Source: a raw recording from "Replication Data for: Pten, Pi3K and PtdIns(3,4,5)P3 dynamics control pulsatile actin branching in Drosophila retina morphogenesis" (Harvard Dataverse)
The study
The authors film living Drosophila retinas (pupal, inferred; exact age not recorded) by confocal microscopy. They compare wild-type eyes with pten3, Pi3K21B and Rac1 Rac2 mutant eyes, Rac1 overexpression and Pi3K-CAAX clones, using reporters of junctions, F-actin, myosin II, Abi, PIP3, Rac1, Pi3K and Pten. Pi3K makes the membrane lipid PIP3 and Pten removes it. In general, each ommatidium shows four cone cells inside two primary pigment cells, surrounded by lattice cells and bristles.

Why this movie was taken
It is one of several F-actin recordings of eyes mutant for pten3 (EGUF method), collected for comparison with wild-type and other genotypes. Grey is Utrophin::GFP, which reports F-actin; the view is face-on. There are 60 frames about 60 s apart, 0 to 59.0 min, at 0.106 µm per pixel. No stimulus is recorded. Each frame is a z projection after z alignment and Gaussian smoothing, shown here downscaled with one fixed contrast and gamma 0.8, so depth is lost and brightness cannot be compared between movies. The eye is curved and the imaged slab thin: dark edges, changes in visible area and fading can reflect focus drift or bleaching, and sudden whole-field jumps are probably stage, focus or animal movement.

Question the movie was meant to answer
In a retina lacking normal Pten function, where is F-actin found, and do its distribution and the cell outlines change over about an hour?

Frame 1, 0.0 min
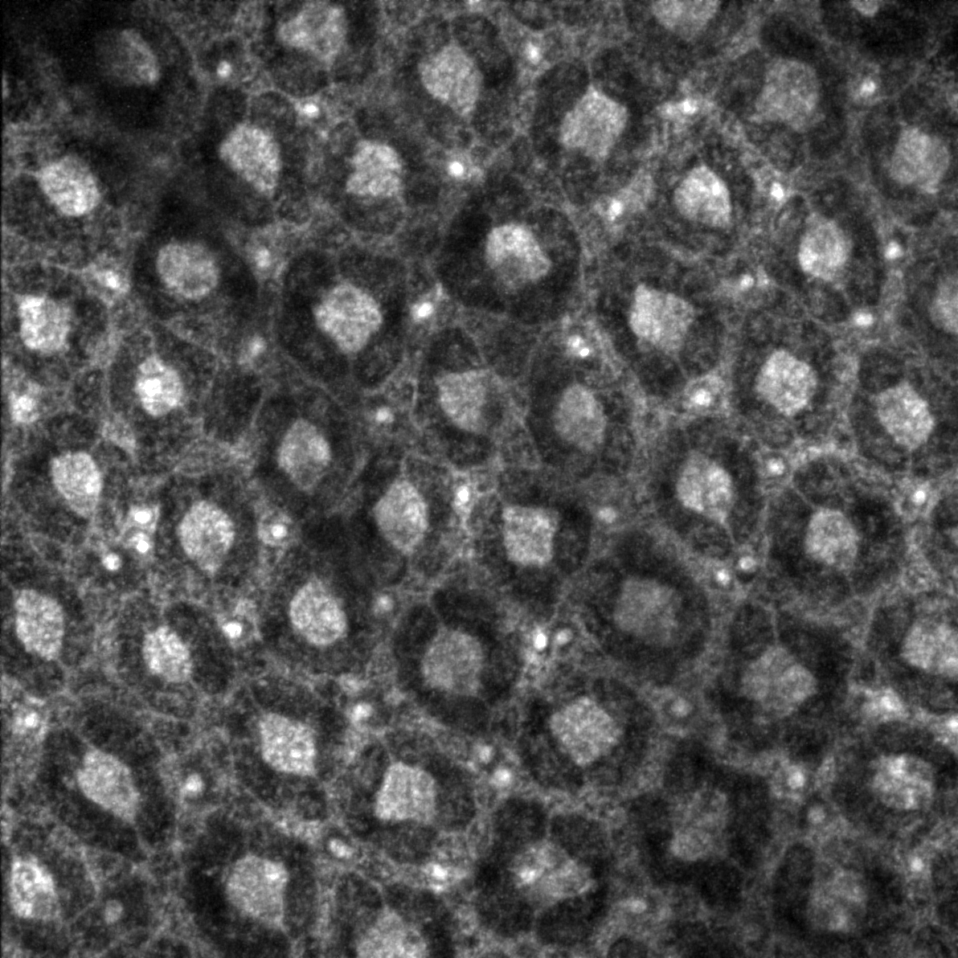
This is a developing fly eye, an epithelium of repeating ommatidia. Each has four lens-secreting cone cells wrapped by two primary pigment cells, while lattice cells and sensory bristles fill the spaces between units. Utrophin::GFP reports F-actin, which normally supports the apical surface and, with myosin II, lets cells contract or push at shared junctions. In work on other cells, PIP3 made by Pi3K promotes Rac activity and branched, protrusive actin; Pten removes PIP3. In this pten3 eye PIP3 is probably raised, so the movie tests whether actin and cell outlines become unstable.

At the start the tissue is already patterned. The cone cells hold the densest broad F-actin, a granular apical cap of about 31 µm² over each four-cell group, probably a meshwork or short microvilli. The primary pigment cells carry only a sparse, patchy mesh, as described before about 30 h of pupal life (PMC12848579), with thin actin lines at some borders. Lattice cells carry an intermediate, uneven meshwork, and the compact, intense spots among them fit the actin-packed bristle cells. Several of these spots sit less than 4 µm apart, as near the left side of the close-up. Such pairs are also present in a second pten3 eye but rare in two wild-type eyes, so bristle spacing may be disturbed here, although ages are unrecorded. Dimmer ommatidia may simply lie deeper on the curved eye. One frame cannot show dynamics.

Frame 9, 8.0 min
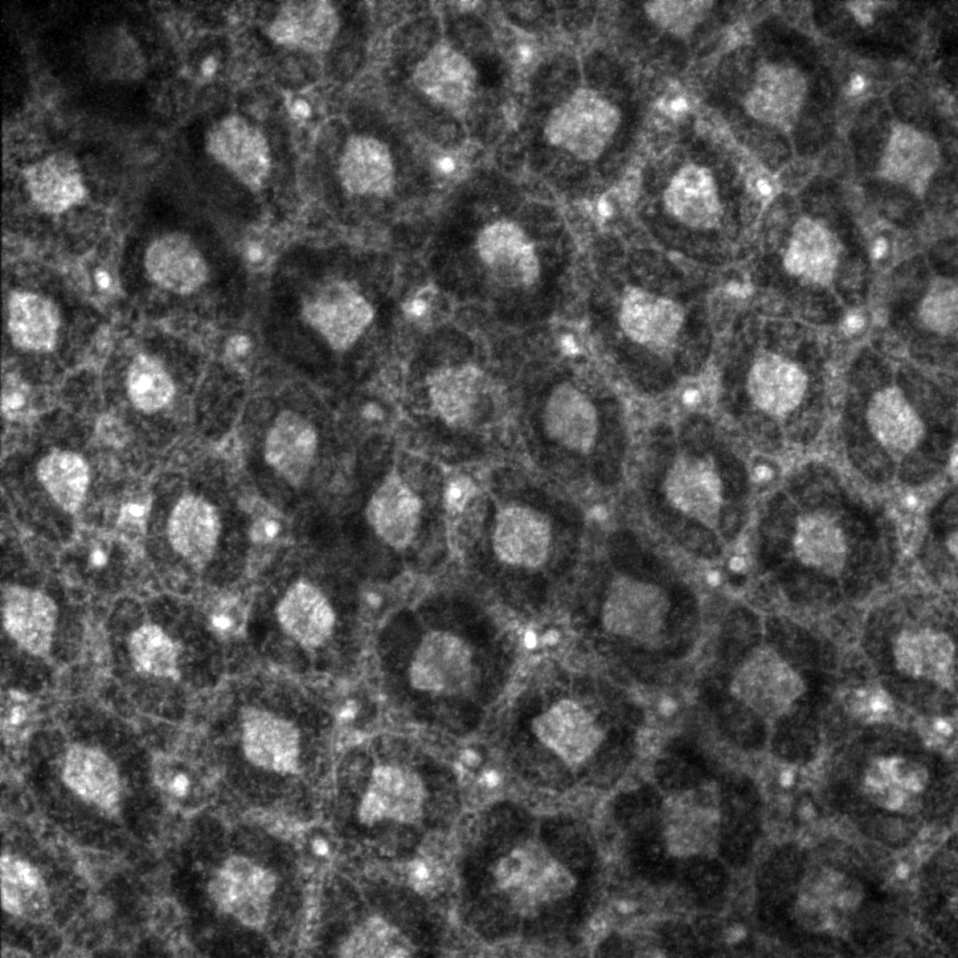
Within minutes, the cone cells reshape the boundary of their shared actin-rich area while the ommatidial pattern stays intact. Near the middle of the eye, one nearly square group becomes more rounded by 8 minutes, while a neighbour to its left, already pointed at the start, stays kite-shaped. Such differences between ommatidia mean that the common sideways shift of the tissue cannot explain them all. Local shifts in actomyosin pull and protrusive actin push at the cone–primary border could do this: in wild-type eyes myosin II is about twice as abundant at cone–primary as at cone–cone contacts (PMC5443664), and pulsing actomyosin in primary pigment cells helps set cone-cell shape (PMC12848579). Tilt or small depth changes could also alter individual outlines.

The granular caps and the lattice meshwork are redrawn between frames, consistent with rapid actin turnover, but their cell-type distribution holds: dense in cone cells, sparse in primary pigment cells. I see no clear neighbour exchange. Among the closely spaced spots I noted at left, one fades within about three minutes, so it may be transient actin or a structure leaving the slab rather than an extra bristle cell.

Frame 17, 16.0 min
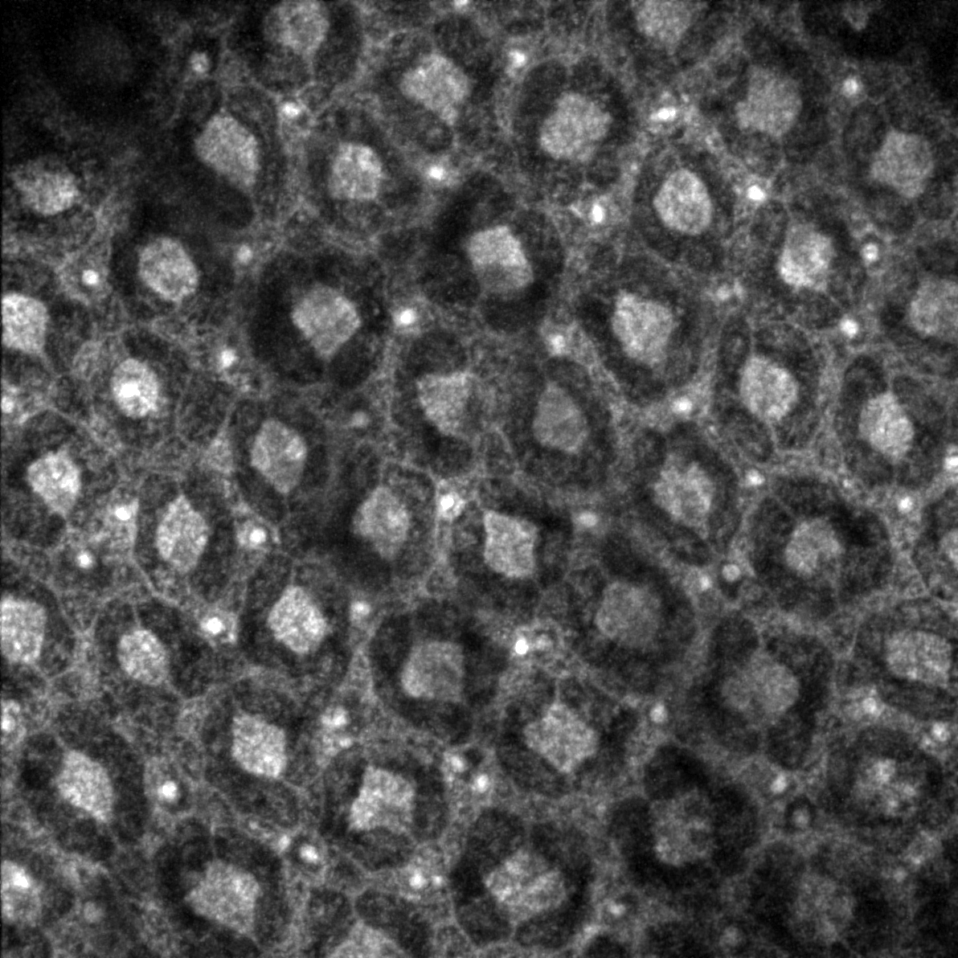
The cone cells continue to change the outline of their shared actin-rich surface, and some changes reverse, pointing to fluctuating forces rather than steady remodelling. The near-square group mid-eye now has sharper corners and inward-bowed sides, while the kite-shaped group to its left has rounded up. Farther left, an oval group keeps a rounded end until about 13 minutes, then forms a clear point. Probably tension along cone–primary borders competes with actin-driven pushing, though Utrophin::GFP alone cannot separate the two.

Some primary pigment cells lose part of their sparse apical meshwork, leaving darker lobes beside the cone cells. Local actin disassembly could explain this, but so could a shift in depth. One cone group at left retains a compact actin spot inside its changing cap, so part of its actin is longer-lived or repeatedly rebuilt. Cell arrangement holds, and nothing here yet ties these fluctuations to Pten loss.

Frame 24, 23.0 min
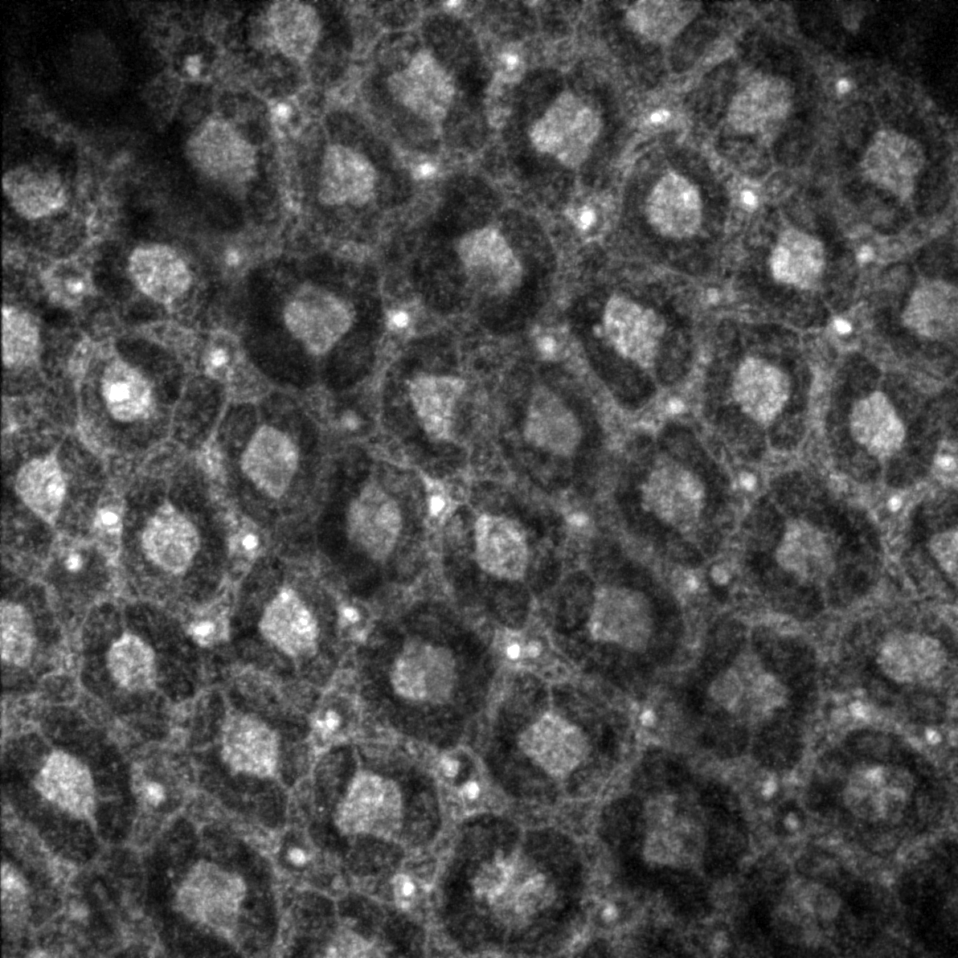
The cone cells keep reshaping their shared surface without settling into a new form, which again fits forces that rise and fall. The left-hand group that had formed a point sharpens it further at 18 minutes, then becomes blunter from 20, with a thin actin line left toward the primary pigment cells. Its neighbour down and to the right draws out its own point at 19–21 minutes, blunts briefly at 22 and is pointed again at 23. The near-square group mid-eye loses its sharp corners and inward-bowed sides. Neighbours are out of step, so each ommatidium probably balances border tension and actin-driven pushing locally.

Cone cells also distribute actin unevenly within some caps. Toward the lower right, one cap has become a bright cross with darker pockets between its arms, as if actin remains along the cone–cone contacts while the apical faces lose it; a slightly different depth would look similar. Another near the lower edge stays streaked and lobed, as it has been from the start. Around one lower-left group, the primary pigment cells darken into a more complete ring, extending the patchy mesh loss seen earlier. I see no clear neighbour exchange.

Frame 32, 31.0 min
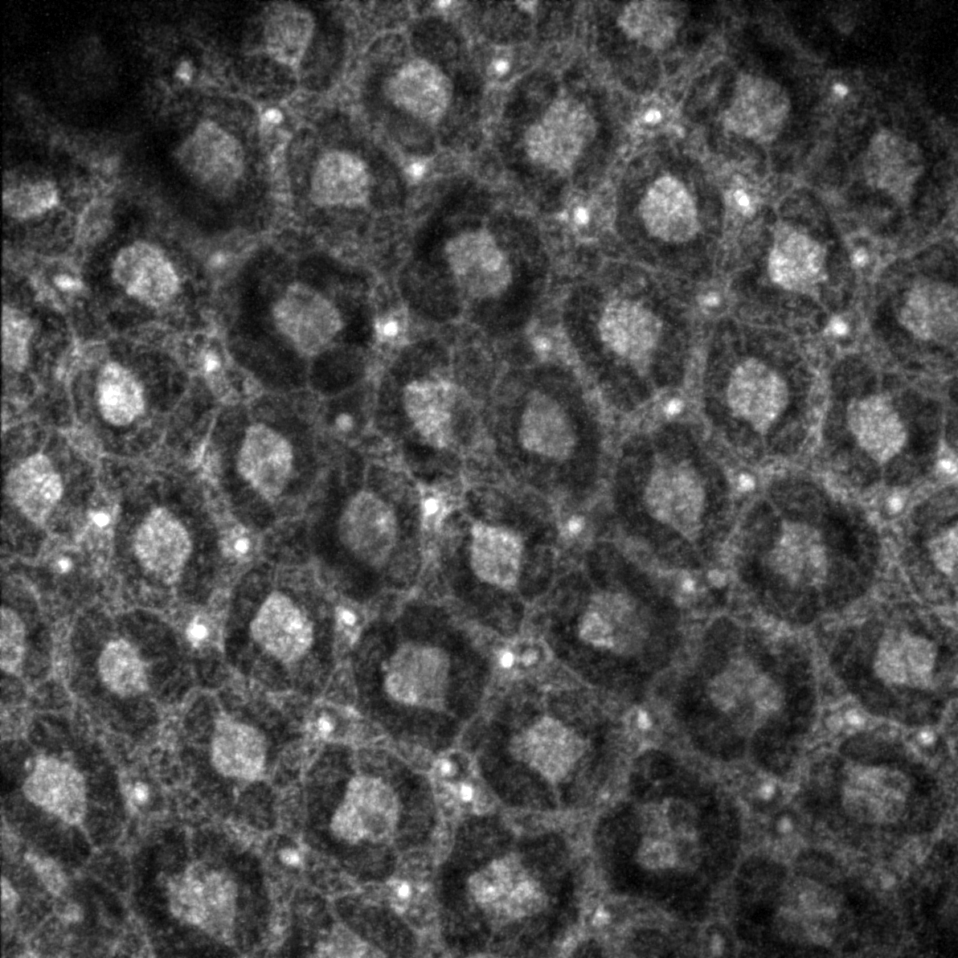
The cone cells are repeating shape changes they made earlier, which strengthens the case for fluctuating forces over steady remodelling of outline. The near-square group mid-eye, which had lost its sharp corners by 23 minutes, has them again. In the close-up, a small angular group stretches into a slanted oval around 26–27 minutes, then becomes compact and rounder by 30–31. Probably its cone–primary borders shorten and relax as actomyosin tension varies, but myosin is not labelled here.

Beneath these fluctuations the caps are slowly widening: across 25 clearly outlined groups the median area has risen from about 31 µm² at the start to 34 µm² now. The cone cells may be enlarging their apical faces, though a gradual change in imaged depth could contribute.

Apical actin is also reorganised reversibly. The cross-shaped cap toward the lower right fills in between its arms by about 29–31 minutes, while the lobed one near the lower edge keeps its dark seam; actin reassembly or a return in depth could explain the filling. The compact spot in the left-hand group has blended into its cap, suggesting a long-lived but not permanent assembly. Bristle spots and cell arrangement persist, with no clear neighbour exchange.

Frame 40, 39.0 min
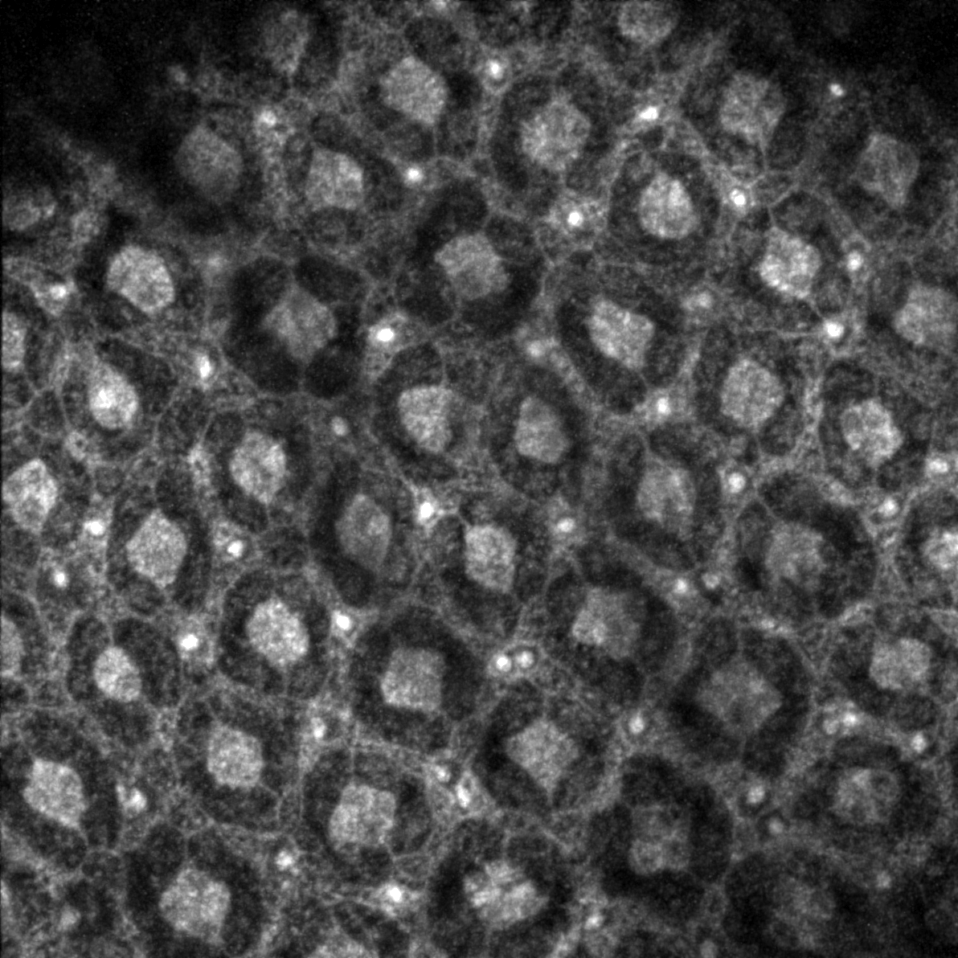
The cone cells again change the shape of their shared actin-rich surface without losing their arrangement. The near-square group mid-eye keeps its corners until about 36 minutes, then becomes a taller, rounder patch by 38–39. This second loss of corners supports recurring swings in border force, though too few have been seen to call them periodic. Neighbours still act independently: in the close-up, one rounded group becomes more diamond-shaped, while the angular group down and to its right rounds off. Probably, tension and protrusive push are balanced locally in each ommatidium.

Actin inside the caps is also redistributed. The faint lower-right cap that had been cross-shaped stays mostly filled, while a diamond-shaped cap nearby opens an actin-poor pocket near its lower corner at 38–39 minutes; one near the lower edge remains cleft. Opposite states in neighbouring groups argue against one uniform focus shift, but not against local tilt. The compact spot in the left-hand group stands out again from about 36 minutes, suggesting repeated assembly rather than one persistent structure. I see no clear neighbour exchange.

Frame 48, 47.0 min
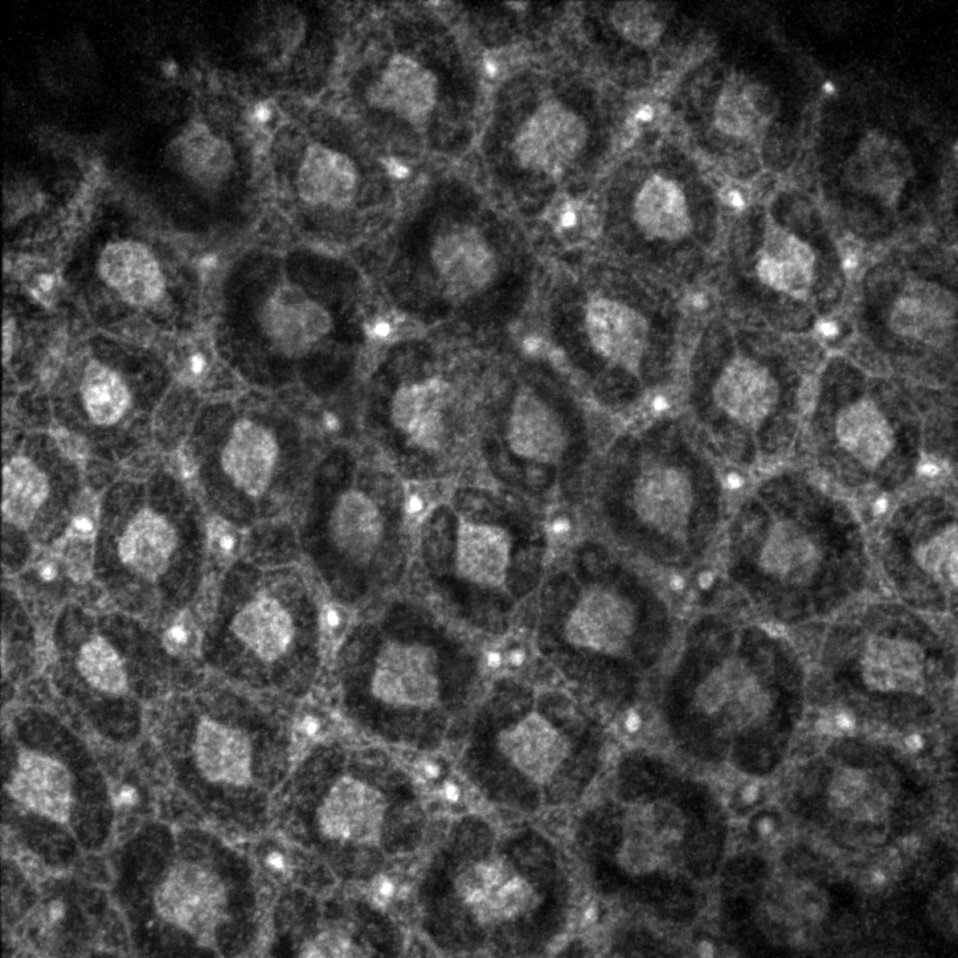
The cone cells go through another round of boundary reshaping. The near-square group mid-eye, rounded at 39 minutes, has sharp corners and inward-bowed sides at 47. This again favours fluctuating pull at the cone–primary borders over one-way remodelling, but not a slow cycle: across clearly outlined groups, outlines differ almost as much after one minute as after eight, so most of the change is quick and irregular, with image grain adding some. Neighbours stay out of step: in the close-up, a blunt, compact group becomes a sharp-cornered, slanted four-sided patch from about 43 minutes, while a diamond-shaped group above and to its left rounds off by 47. The small group between them stretches into a slanted oval, much as a small group did around 26–27 minutes.

Just above mid-eye, one group's cap loses its clear edge as actin mesh brightens over the primary pigment cell facing its right-hand neighbour. The primary cell may be assembling apical actin, the reverse of the earlier mesh loss, but local tilt could also do this. The cap near the lower edge stays lobed. I see no clear neighbour exchange.

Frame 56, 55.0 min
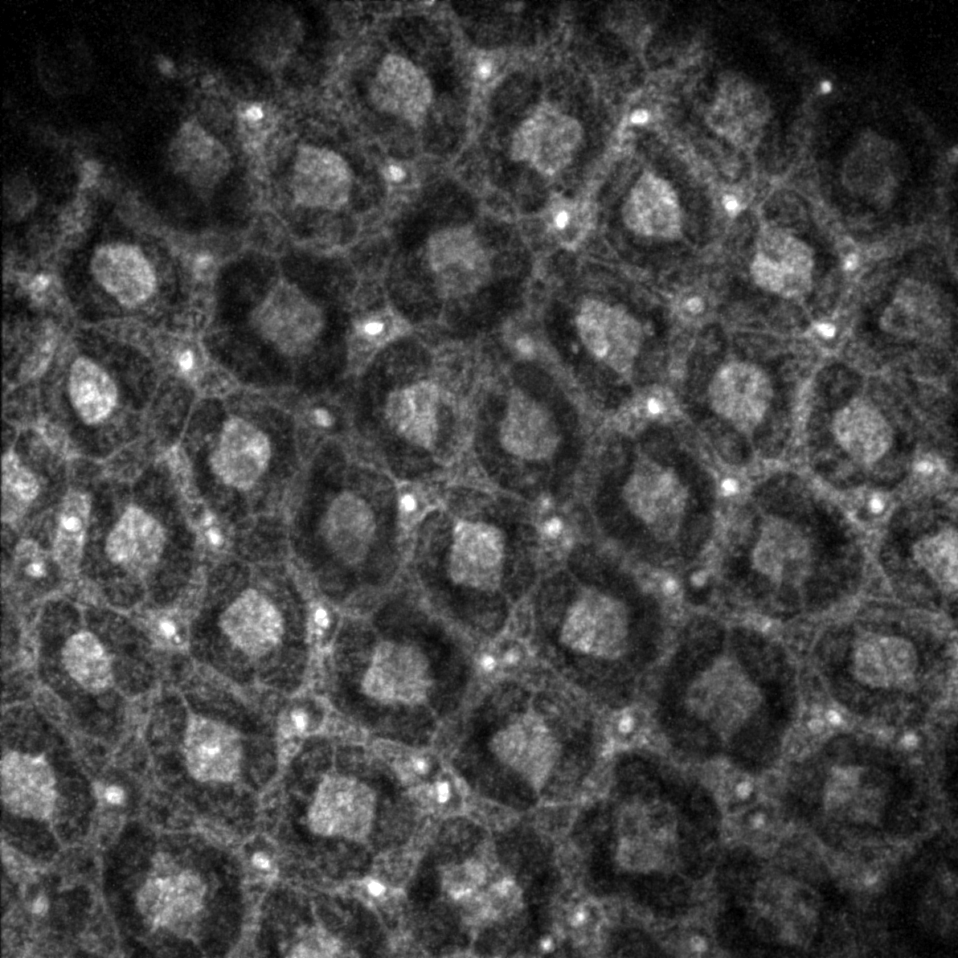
The cone cells assemble a new dense actin structure inside one cap. In the slanted four-sided group of the close-up, a compact spot appears around 51 minutes, becomes a short bar by 52 and persists to 55. Because it lies well inside the cap and its neighbours do not brighten with it, it is probably a local actin focus near a cone–cone contact, like the left-hand group's recurrent spot, though a structure entering the slab is possible. Meanwhile this group becomes squarer, and the group above and to its right sharpens into a diamond by 51–52 minutes, then blunts again.

The mid-eye near-square group has once more lost its bowed sides. Just above it, the cap edge blurred at 47 minutes is clear again, so the primary cell's extra mesh was transient or a tilt effect. The faint lower-right cap that had filled in becomes uneven again by 54–55, and the one near the lower edge stays lobed, with bright streaks beside a dark seam. The cells keep their arrangement.

